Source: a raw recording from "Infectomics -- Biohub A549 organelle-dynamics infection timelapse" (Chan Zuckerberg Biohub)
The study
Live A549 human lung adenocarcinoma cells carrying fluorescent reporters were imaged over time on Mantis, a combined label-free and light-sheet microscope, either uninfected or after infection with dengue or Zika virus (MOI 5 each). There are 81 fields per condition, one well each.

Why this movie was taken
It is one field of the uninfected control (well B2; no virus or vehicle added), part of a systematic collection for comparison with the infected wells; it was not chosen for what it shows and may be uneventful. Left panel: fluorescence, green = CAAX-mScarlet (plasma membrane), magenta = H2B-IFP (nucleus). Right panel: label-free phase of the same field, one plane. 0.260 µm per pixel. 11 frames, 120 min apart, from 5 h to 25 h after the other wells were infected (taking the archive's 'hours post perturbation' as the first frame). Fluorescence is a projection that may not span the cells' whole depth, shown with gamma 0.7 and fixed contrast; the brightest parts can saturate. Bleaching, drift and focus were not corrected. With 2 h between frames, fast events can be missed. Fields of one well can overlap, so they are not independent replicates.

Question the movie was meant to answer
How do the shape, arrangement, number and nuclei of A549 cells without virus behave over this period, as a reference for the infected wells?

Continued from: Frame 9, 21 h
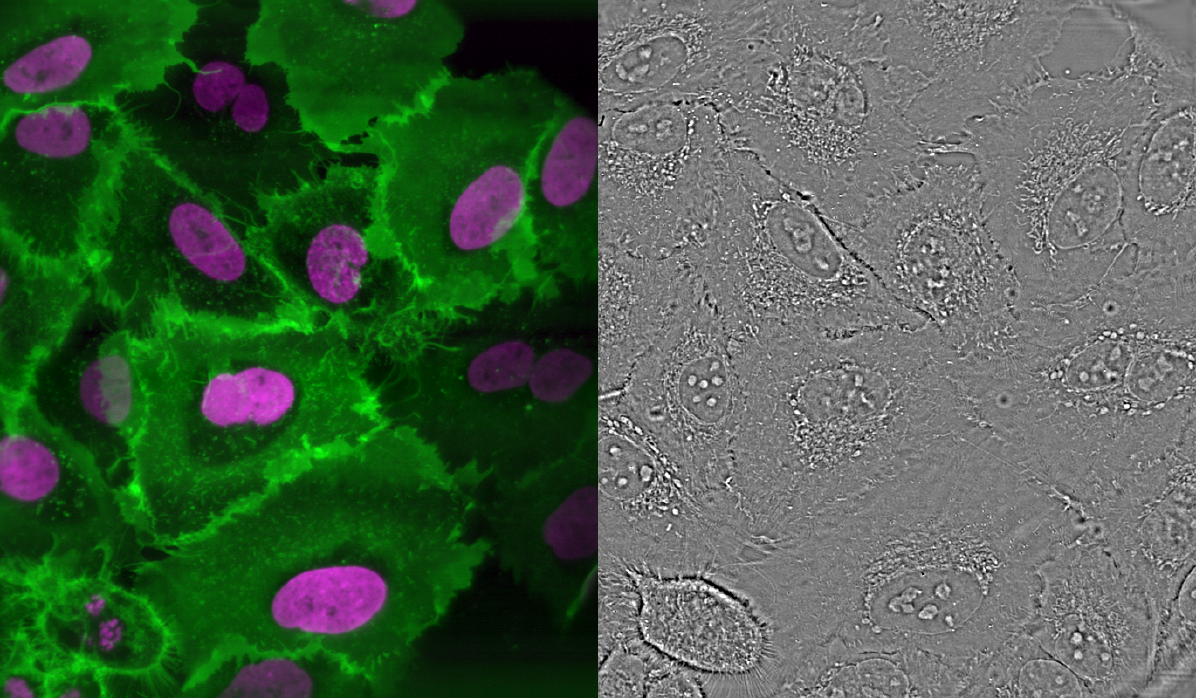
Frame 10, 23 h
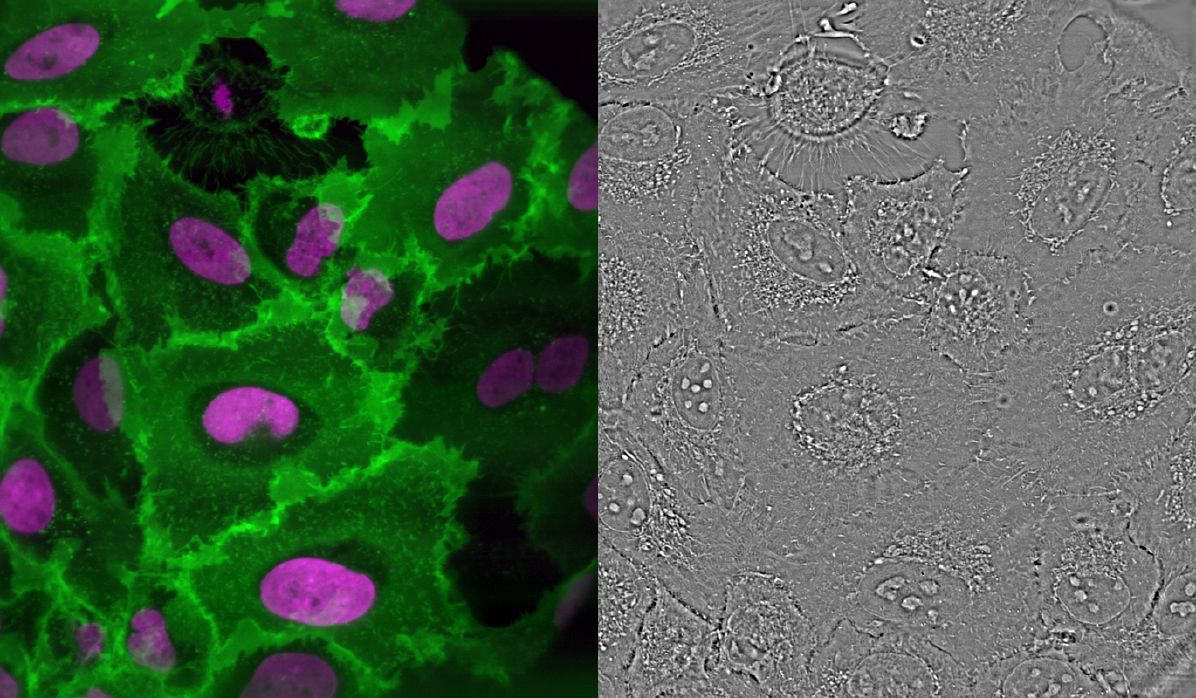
The population has become proliferative: two more cells have apparently divided, adding to the corner cell, and another has entered mitosis. The lower-left rounded cell has been replaced by two flattening cells, so its H2B clumps were mitotic chromosomes rather than apoptotic fragments. Their nuclei are unequal, about 65 and 140 µm², and the smaller has two or more tiny H2B bodies beside it, probably micronuclei or lobes not yet merged. Missegregation could cause this, but part of a still-tall daughter may also lie outside the projection. The small upper neighbour has likewise given way to two adjacent cells, separated by a CAAX-rich border. Their small, irregular nuclei already show nucleoli, so mitosis, cytokinesis and early respreading fit within two hours. One has a small H2B bud facing its sister. The parent's mottled, notched nucleus at 21 h may therefore have been preparing for mitosis, rather than only being indented by a lamella.

The paired-nuclei cell has rounded, reopening substrate and leaving radial retraction fibres, which in other cells keep the mitotic body loosely attached through integrin [PMC7423972]. Its H2B now forms one compact bar, probably a metaphase plate seen edge-on. Two nuclei can pool chromosomes on one spindle, so this does not settle whether they were linked.

The central cell's waisted nucleus is now deeply notched on one side, while remaining in interphase.

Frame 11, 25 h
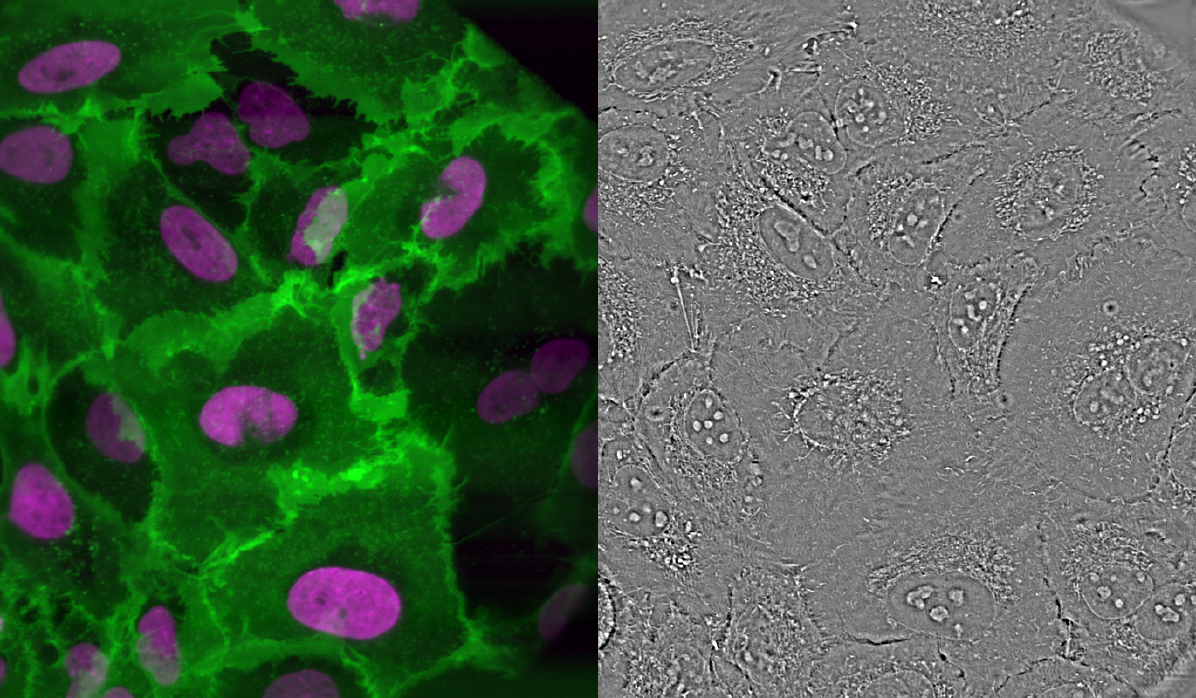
The paired-nuclei cell has completed nuclear division and probably cytokinesis. Its compact H2B plate has been replaced by two decondensed, lobed nuclei with nucleoli, and a CAAX-labelled border beginning between them suggests two daughters. They have respread over the ground marked by retraction fibres. Their nuclei, about 220 to 230 µm², are only modestly larger than those of the small neighbour's daughters, about 180 and 215 µm², and so say little about ploidy. If the parent was binucleate, pooling both sets on one spindle would give two mononucleate, higher-ploidy cells; in human bronchial epithelial cells, bipolar division of binucleate cells does yield near-tetraploid mononucleate daughters [PMC5355243].

The small neighbour's daughters are separating: one has elongated, and a small gap has opened between them. Their nuclei are still irregular and carry small H2B buds, which are probably micronuclei or nuclear blebs left by imperfect chromosome segregation. The right-hand cell's nucleus, an interphase one, has also become notched, while the central nucleus keeps its notch. The central and upper-left cells now share a wider CAAX-rich band, probably greater overlap. At the sheet's left edge a cell only partly in view has domed with a sharp phase border, perhaps another mitosis.

This uninfected field thus shows three apparent divisions and a probable fourth, continual rearrangement, frequent nuclear deformation and no clear cell death at these time points.

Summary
A549 cells make a mobile epithelial sheet: protrusion at their margins advances them, contraction draws in nuclei and rears, and adhesions hold neighbours until they are pulled apart or replaced. From 5 to 11 h, about a dozen cells spread from a loose cluster, exchanged neighbours and carried nuclei up to nearly 30 µm between frames. From 13 to 19 h, they remodelled the upper opening: a smooth, probably tensile arc formed and then ruffled again, while the small upper neighbour domed and re-flattened without dividing. By 21 h, cells from both sides had largely closed that opening, the lower-left cell had rounded with condensed H2B, and the corner cell beside it had probably divided. By 23 h, the lower-left cell and the small neighbour had each apparently been replaced by two cells, while the paired-nuclei cell showed a metaphase-like plate; by 25 h, two interphase nuclei had replaced it. Nuclei repeatedly notched, narrowed or rounded, and no clear death was seen.

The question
The movie answers the question partly. Without virus, cells change from separate, fringed shapes (5 h) to a nearly continuous sheet of broad, overlapping cells (15 to 25 h), with open substrate falling from roughly a third of the view to about a tenth by 15 h and almost none at 25 h. Number rises from about twelve to just over twenty in view, counting nuclei cut by the edge, but three apparent divisions and a probable fourth (all seen from 21 h on) explain only part of this; migration into the field probably supplies the rest. Most nuclei stay interphase with visible nucleoli, yet lobed, notched and paired nuclei occur throughout, and small H2B buds follow division, so these features alone cannot indicate infection. Two-hour sampling leaves mitotic duration and brief events unresolved. One field cannot give population rates or show how infected wells differ.

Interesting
1. A cell with paired nuclei, joined by a fine H2B thread at 11 and 13 h, rounded, formed one H2B plate (23 h) and gave two nuclei (25 h), while the right-edge cell kept paired nuclei from 5 to 25 h without dividing. The thread suggests a chromatin bridge from an earlier faulty mitosis. Shared mitosis could turn such cells into mononucleate, higher-ploidy ones, as reported for binucleate bronchial epithelial cells [PMC5355243]. Moderately sure of the division and thread, unsure of ploidy. Test with minute-scale 3D imaging, then DNA or centromere counting in tracked daughters.

2. Small H2B bodies accompany the smaller, lower-left daughter nucleus (23 h) and both daughters of the small neighbour (25 h), probably micronuclei or blebs from chromosome missegregation in this cancer line. Moderately sure they are real, unsure of origin. Test with centromere and lamin labels through anaphase.

3. The central nucleus was oval until 15 h, notched from 17 h and deeply indented at 23 and 25 h, beside clustered organelles. Its projected H2B roughly halved from 13 to 25 h while the lower cell's stayed steady, so part of it may have left the projected depth; organelle or cytoskeletal pressure and a weak lamina are alternatives. Test with 3D lamin, microtubule and organelle imaging.

4. CAAX-rich sheets with sharp edges cross neighbours' nuclei (11, 21, 25 h), suggesting that cells crawl over or under one another, with incomplete contact inhibition of locomotion. Moderately sure; dorsal folds are an alternative. Test with two-colour mosaic membranes, axial sections and E-cadherin perturbation.

